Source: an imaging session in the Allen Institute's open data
# Surges in a resting visual cortex, and the weakened responses that come with them

When this mouse sat quietly, the upper layers of its visual cortex were swept by sudden surges of activity. The whole imaged area brightened in about 60 milliseconds, faded, and often brightened again a second later. This happened 791 times in an hour, and only once while the mouse was running.

The surges look like mass firing, but they seem to lie mainly in the neuropil, the mesh of axons and dendrites between the cell bodies. Few cell bodies responded strongly. When a surge coincided with a picture, the cells gave only half their usual response to that picture. The moments when this tissue was brightest were therefore among its least informative about the screen. The surges may be an ordinary feature of resting cortex, although they also resemble an abnormal discharge known from related transgenic mice.

## The circuit and the experiment

Excitatory neurons in layer 2/3 of primary visual cortex combine input from layer 4, the thalamus, their neighbours and other cortical areas, and pass the result to higher visual areas. Each responds to particular features in a small part of the scene. Inhibition keeps their firing sparse, and the animal's arousal changes how readily they fire.

The mouse was a 140-day-old male from the Allen Institute's V1 Deep Dive project. Its excitatory neurons made GCaMP6s, a protein that brightens when activity lets calcium in. A two-photon microscope followed six planes, 146 to 226 µm deep and nominally 400 µm wide, six times a second. They held about 1,140 neurons, counting cells seen in several planes once. Because the planes were scanned in turn, their shared neuropil signal could be followed 37 times a second. About two-thirds of the recorded brightness was a constant background, so the percentage changes in brightness below understate the true ones roughly threefold.

The mouse had no task. Head-fixed on a wheel, it saw drifting stripes (gratings) that filled the screen or a small patch, flashed spots, natural pictures, a film and five minutes of grey. It ran for 11% of the time, mostly in one eight-minute episode. All measurements below come from this one session.

## 1. Surges fill the neuropil but drive few cell bodies strongly

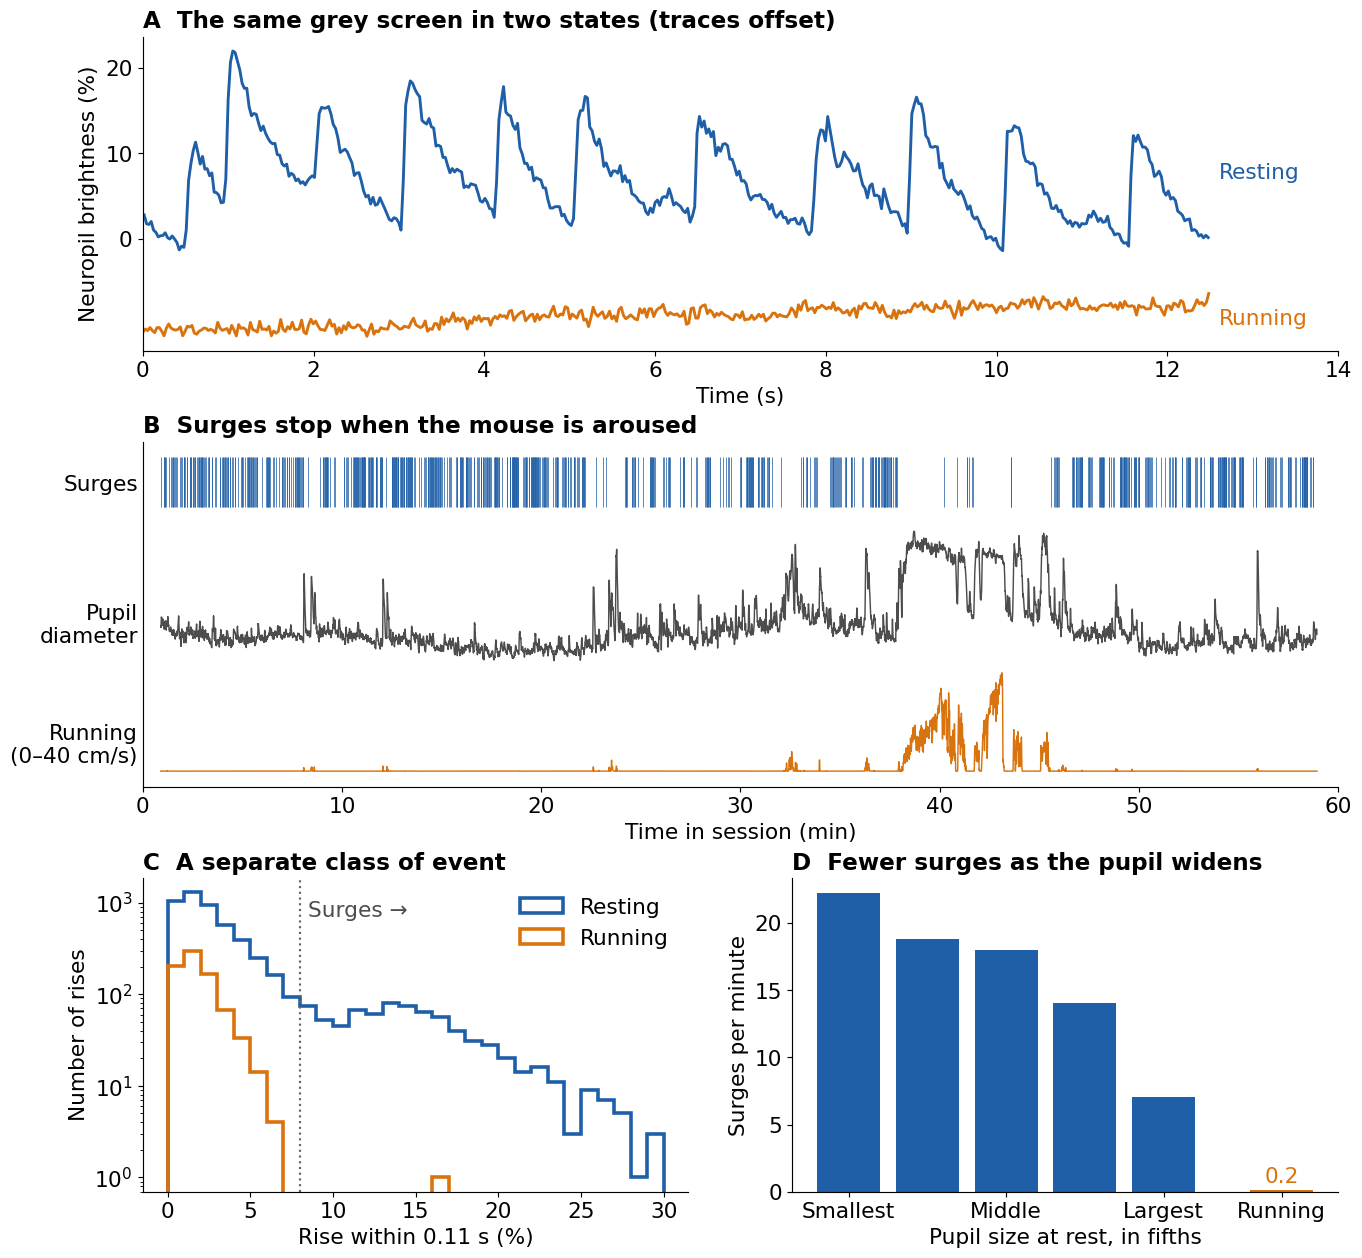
A surge here means a rise of at least 8% in the brightness of the whole neuropil within 0.11 s. Surges formed their own hump in the distribution of sizes, on the tail of the many smaller fluctuations (panel C). On the grey screen the typical surge was 13% high and fell halfway back in 0.3 s. All six depths took part, and in 98% of resting surges every 100 µm square of the field brightened.

Surges often came in trains (panel A shows a particularly regular one). On the grey screen, half of the intervals lay between 0.7 and 1.7 s. Only 2% were shorter, where random timing would give 22%.

Cell bodies brightened about as much as their surroundings, but most of this was probably glow from the neuropil. It faded just as fast, whereas a cell's own calcium transients took about a second to halve. With the glow fully removed, 0.6% of cells began a large transient at a surge, about the same fraction as at nearby moments without one. A milder correction gave 1.3% against 0.4%, still very few. Single spikes in many cells would mostly be missed.

One reading is that a surge is a brief, synchronous volley in excitatory axons and dendrites, which inhibition stops before many local cells can fire bursts. The volley could come from those single local spikes, deeper layers, the thalamus or distant cortex. Neither its source nor the inhibitory cells were visible.

## 2. Surges stop when the mouse is aroused

The resting cortex produced 16 surges a minute. At that rate the 6.3 minutes of running should have held about 100. They held one, and it was the response to the first grating after a grey pause. During that pause, the only long stretch of running in front of a blank screen, the neuropil was almost flat (panel A). It fluctuated a tenth as much as in a typical resting stretch.

Movement was not needed to suppress surges. With the wheel still, their rate fell from 22 a minute when the pupil was smallest to 7 when it was largest (panel D). The relation held within stimulus blocks, so neither the choice of stimulus nor slow drift explains it. After the mouse stopped moving, surges returned gradually: 1.6 a minute in the first five seconds, 10 in the next five, and the full rate after about 20 seconds.

In other work, pupil dilation tracks the activity of noradrenaline and acetylcholine axons in cortex, with acetylcholine staying high throughout locomotion (Reimer and colleagues, 2016). These transmitters probably hold the circuit in a state that cannot surge, and the slow return may reflect their fading influence.

## 3. The screen can trigger a surge

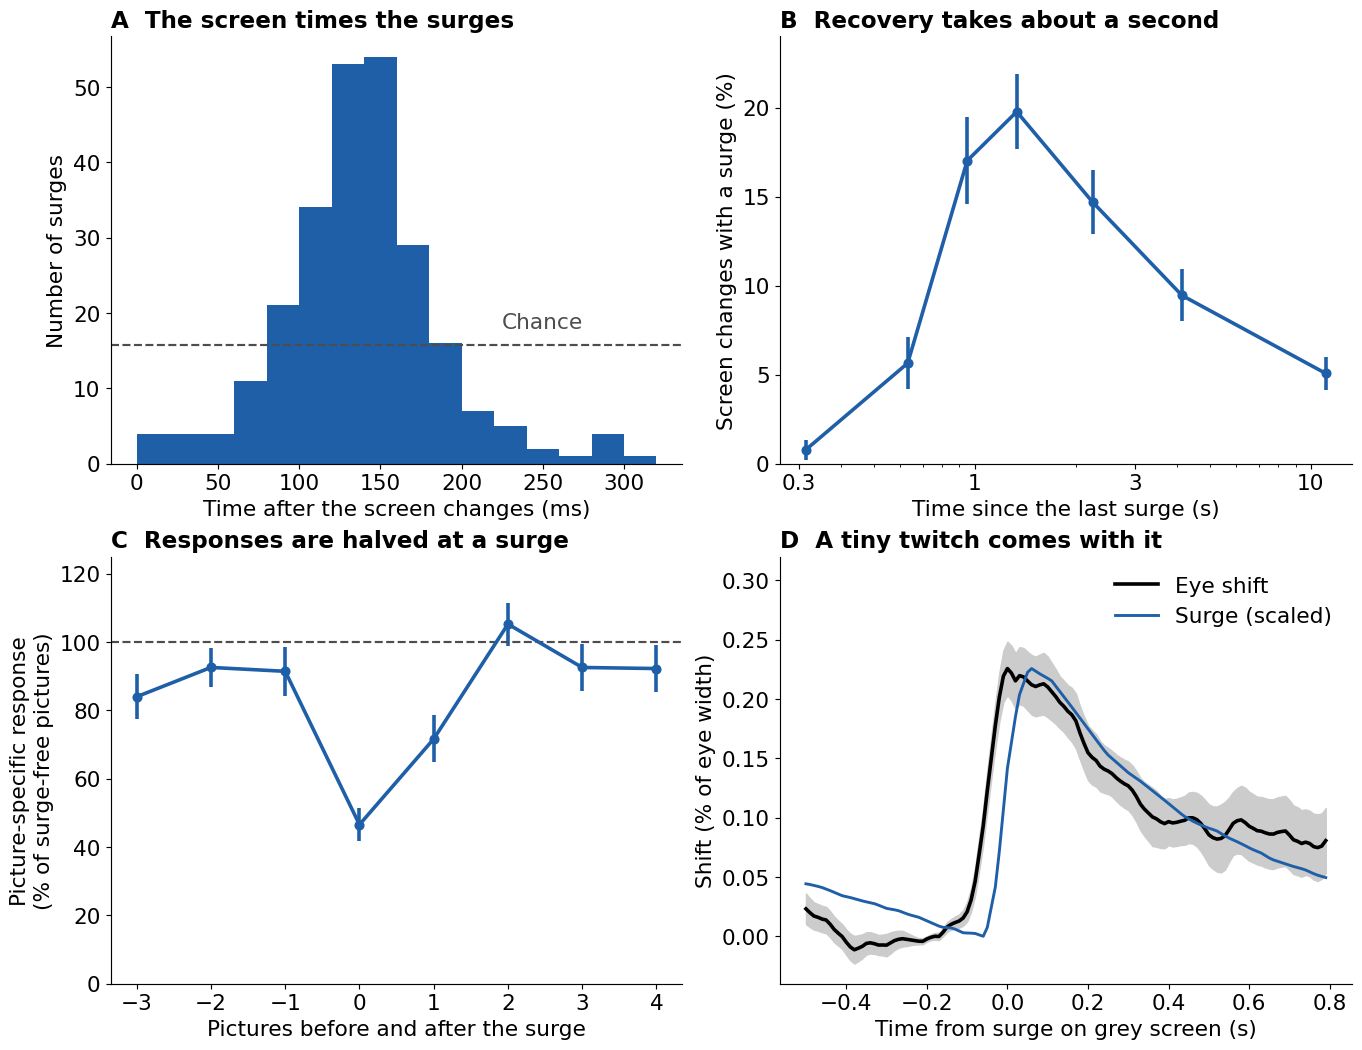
Spots and pictures changed about three times a second, and the surges locked to that beat. Of 250 resting surges during these stimuli, 76% fell between 80 and 180 ms after a change, a window covering 32% of the time. The median delay was 138 ms (panel A).

These stimuli changed the timing of surges more than their number. The rate was 19 a minute during spots and pictures, and 21 on grey, although at matched pupil size the spots gave somewhat more, 28 a minute. Full-screen gratings clearly added surges, with 23 a minute against 12 in the grey gaps between them. The small patch added none, and the film came with only 12 a minute.

Whether a change of screen set off a surge depended on the circuit's recent past (panel B). A third of a second after a surge, under 1% of changes did so. After about 1.3 s, 20% did. The probability then fell to 5% once six seconds had passed, as expected if the cortex drifts in and out of a surge-prone state. The largest surge of the hour, 38%, came 1.1 s into the pictures that ended the five minutes of grey, though that is a single event.

The circuit thus behaves like an excitable system that needs about a second to recover. On this view, arousal sets how close it sits to threshold, and a visual input can tip it over. Depleted synapses or slow inhibition could supply the recovery time.

## 4. A picture that meets a surge draws half the response

Each natural picture raised activity in its own small set of cells. During a loop of 12 pictures, 51 of 480 presentations coincided with a surge. On those, the picture's characteristic pattern of activity reached only 47% of its usual strength (panel C). The preceding picture was almost unaffected, at 91%. The next reached 72%, and the one after that, about 0.6 s later, was back to normal.

The loss mattered for what the population could convey. Its activity identified the picture on 84% of ordinary presentations and on 57% of those with a surge. In a separate block of 118 pictures the pattern weakened similarly, to 53% of its usual strength. Neither result was matched when surge times were shifted at random. In the 12-picture loop, the figure of 47% stayed the same whether more or less neuropil glow was removed.

A sharp loss lasting two pictures fits a wave of inhibition following the volley, which would catch the selective cells just as their own input arrives. The reverse order is also possible: a momentary lull in the circuit might both weaken the response and permit the surge. Either way, brighter tissue meant less information about the scene.

## 5. A tiny twitch accompanies the surges

At a surge, the whole eye shifted slightly in the camera image, with pupil, corneal reflection and eye outline moving together (panel D). On the grey screen the shift averaged 0.2% of the eye's width. It went in the same direction in 90% of surges there, and in 77% of all resting surges. It led the calcium signal by about 50 ms, which is too little to establish which came first, given the indicator's own delay.

This raises the worry that surges are just movements of the brain under the microscope. Several observations say otherwise. Cells that were already bright stayed bright through a surge, whereas a loss of focus would have dimmed them. Twitch size was unrelated to surge size overall (correlation 0.04, though 0.25 on grey). Of about 1,200 much larger jolts of the eye, only a few per cent coincided with a surge, close to chance. And running, the most vigorous movement of all, produced almost none.

The twitch hints that a surge extends beyond visual cortex to circuits that move the face or body. Steinmetz and colleagues (2017) described widespread discharges, like those seen between epileptic seizures, in some GCaMP6 mouse lines. Those came 6 to 30 times a minute with a refractory period of 0.5 to 1 s, and the authors noted that they may appear mainly in neuropil. The surges here match on all three counts.

Against this, those discharges appeared in only two of nine mice from the two lines most like this one, were usually absent from visual cortex, and had no obvious behavioural sign. Healthy cortex also becomes synchronous in quiet wakefulness. Without an electrical recording the question stays open, and these surges should not be assumed typical of normal mice.

## 6. The cells are more selective during running

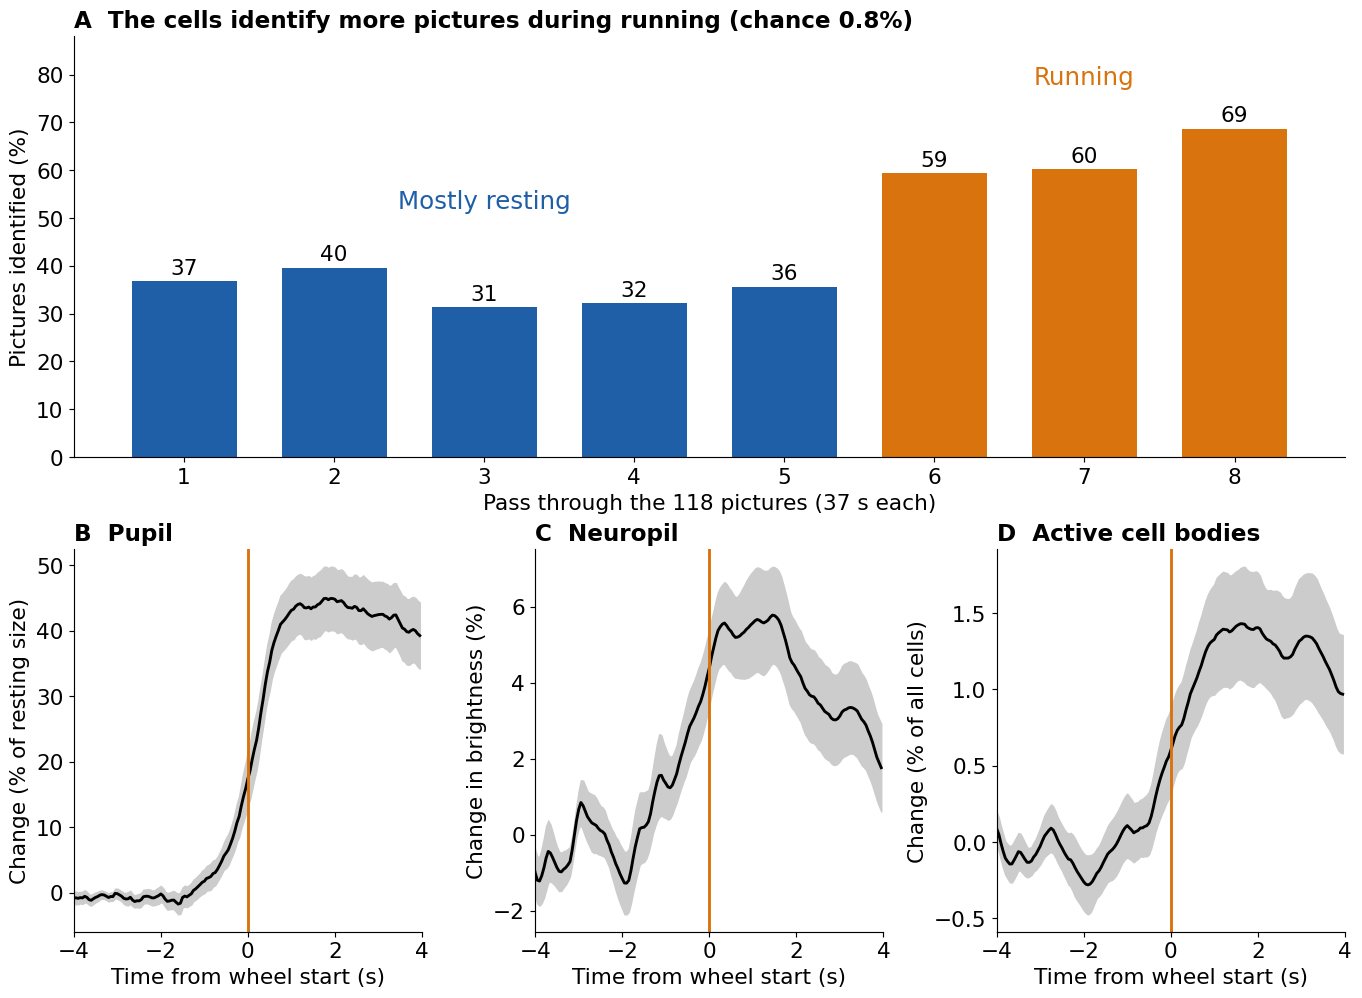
The mouse happened to start running after five of eight passes through the 118 pictures, so this comparison rests on one episode. From a single 0.3 s presentation, the population identified the picture 33% of the time at rest and 63% during running, against a chance level of 0.8% (panel A). Both figures use the patterns seen on other, running passes as the reference. Resting passes did worse still with a resting reference, at 26% or less.

Average activity in the cell bodies changed modestly, with estimated firing up by about a fifth. The larger change was in how it was distributed. The variance in a cell's response that depended on the picture more than tripled, while trial-to-trial variance rose by a tenth at most. The share of cells with repeatable picture preferences grew from 11% to 26%. Meanwhile the neuropil's indiscriminate pulse at every picture change halved, from 2.3% to 1.1%.

Removing surges is not the explanation. Resting presentations more than three seconds after a surge still scored 33%. Nor is gaze, since resting presentations with the eye in its running position scored 35%. Familiarity is unlikely, because the first five passes showed no upward trend. Patch gratings also became easier to identify during running, rising from 52% to 71%.

Better coding during locomotion is well established (Christensen and Pillow, 2022). Here it seems to involve two separate changes: the shared surges stop, and preferred inputs are amplified. Altered inhibition or stronger thalamic drive could do the latter. The pupil was also 1.8 times wider, so extra light on the retina may contribute.

The transition began before the wheel turned (panels B to D). Across 23 starts, most of them brief shuffles, the pupil began to widen and the neuropil brightened by about 2% in the last second. The face was already moving by then, so this need not be a signal of intention. Cell bodies followed later, around the start itself, with the active fraction rising from 2.1% to 3.3%. Surges gave no clear warning. In the five seconds before a start they came at about 60 to 100% of their earlier rate, depending on how small a movement counts as a start. In the five seconds after, they all but vanished.

## 7. The cells keep an orderly map of space

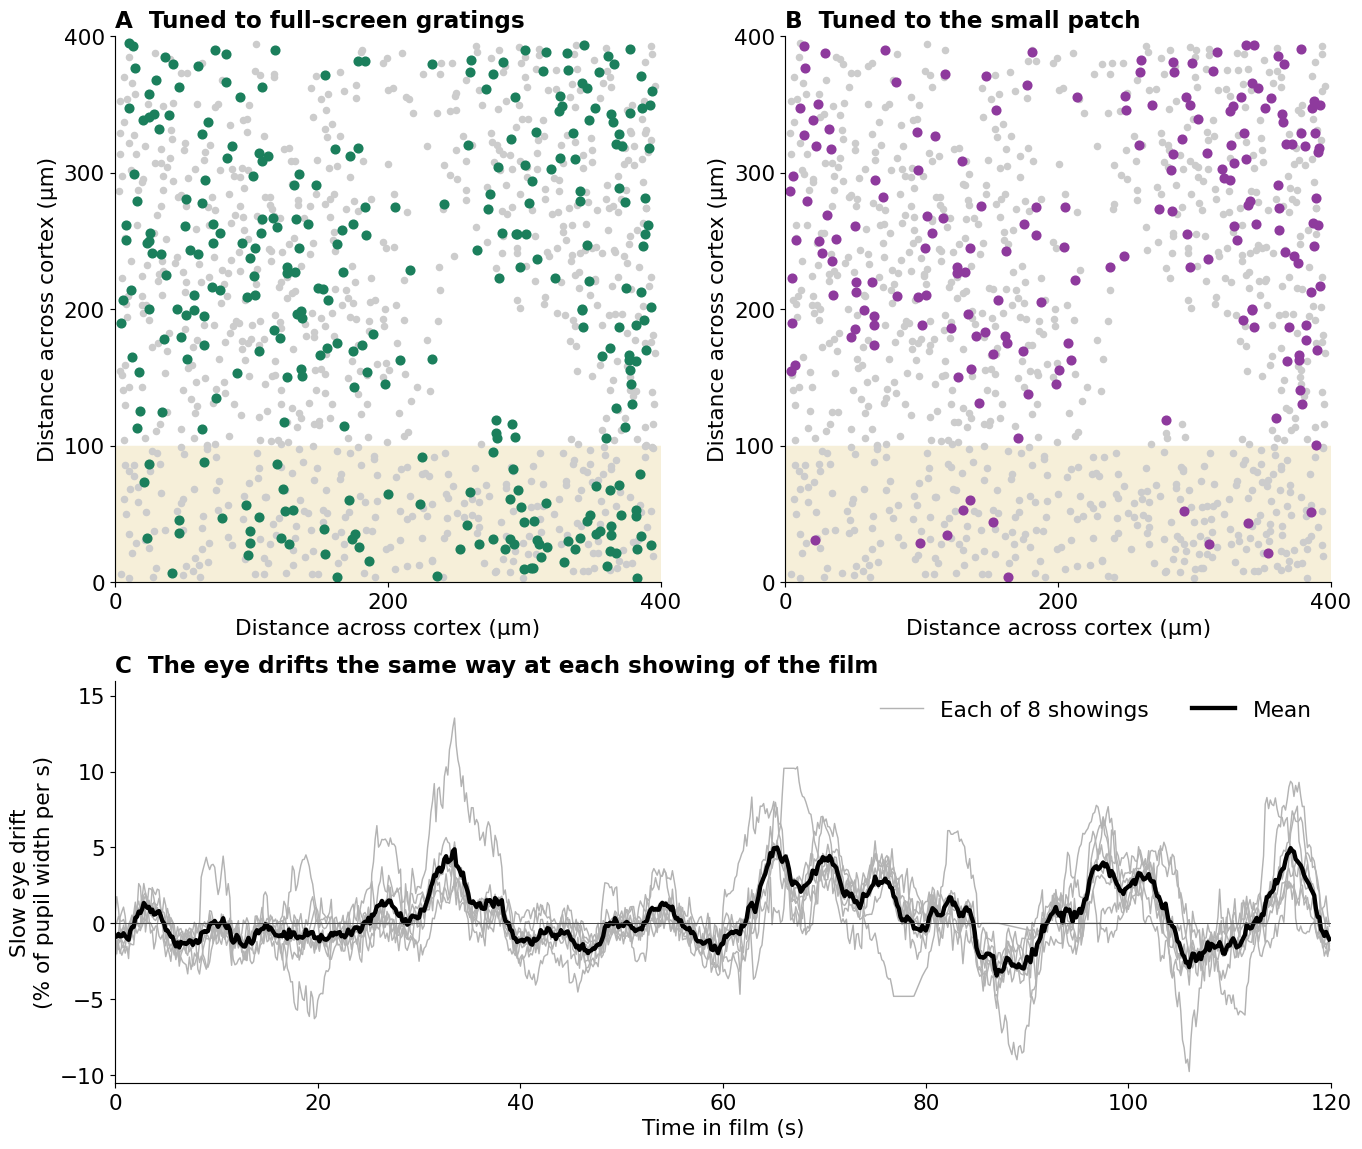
The basic visual properties were conventional. Full-screen gratings revealed tuning in 26% of cells and the patch in 17%, while flashed spots located a receptive field in 17%. The full-screen share ranged from 22% to 30% across planes, with no trend over this shallow span of depth. Only a few per cent of cells became more active when a grating ended.

Receptive fields shifted horizontally by roughly 7° for every 100 µm of cortex, and the edge of the patch apparently fell within the imaged area. In the shaded strip of panels A and B, only 4% of cells were tuned to the patch, against 26% at the opposite side. Those cells were healthy, since full-screen gratings gave 24% and 29% in the same two strips. (The empty region is probably a blood vessel's shadow.)

The neuropil's response to spots followed the same map, also at about 7° per 100 µm. Yet in the shaded strip it still brightened by 2.0% for the patch, close to its 2.4% for the full screen. A grating may thus stir axons and dendrites over a wider area than it drives selective firing.

In the half of the field that the patch covered best, 16% of tuned cells clearly preferred the patch and 26% the full screen, where chance would give 2.5% each. These shares are for rest, since the mouse ran far more during the patch. The first group probably receives inhibition from the surrounding scene, while the second may need a larger area to drive it.

Preferred orientation had almost no map. Cells 20 to 80 µm apart shared it in 19% of pairs, and cells over 250 µm apart in 17%, the chance level. Cells stacked within 10 µm of one vertical line shared it in a quarter to a third of pairs, but light leaking between planes could produce that.

## 8. The film steers the eye, and the response varies with gaze

The two-minute film reached far more cells than gratings did, partly because it offered more to respond to. Across eight showings, 81% of cells had some repeatable response, and 31% had a correlation above 0.2 between showings.

The eye repeated itself too (panel C). Its slow drift followed a similar course each time, with correlations between showings of 0.55 and 0.40 along the two camera axes. Pupil size repeated far less, at 0.11. The likely cause is the optokinetic reflex, which makes the eye follow large moving scenes. In keeping with that, full-screen gratings pulled the eye five to six times faster than the patch did.

Where the eye ended up mattered to the cells. When gaze at a given moment of the film closely matched between two showings, the population patterns correlated at 0.54. When gaze differed by more than about 0.4 pupil widths, as in roughly one comparison in seven, they correlated at 0.40. This held with pupil size matched. Part of what looks like unreliable cortex is therefore probably a faithful response to a shifted retinal image.

## What this circuit shows

These layer 2/3 cells carried a sparse, spatially ordered account of the scene, whose quality varied on at least three timescales. At a surge, picture responses halved, and they recovered within about 0.6 s. Over many seconds, the account shifted with drifting gaze. During one run lasting minutes, the cells identified nearly twice as many pictures. Overall brightness was a poor guide throughout: it peaked when the account was weakest and changed little when the account was at its best.

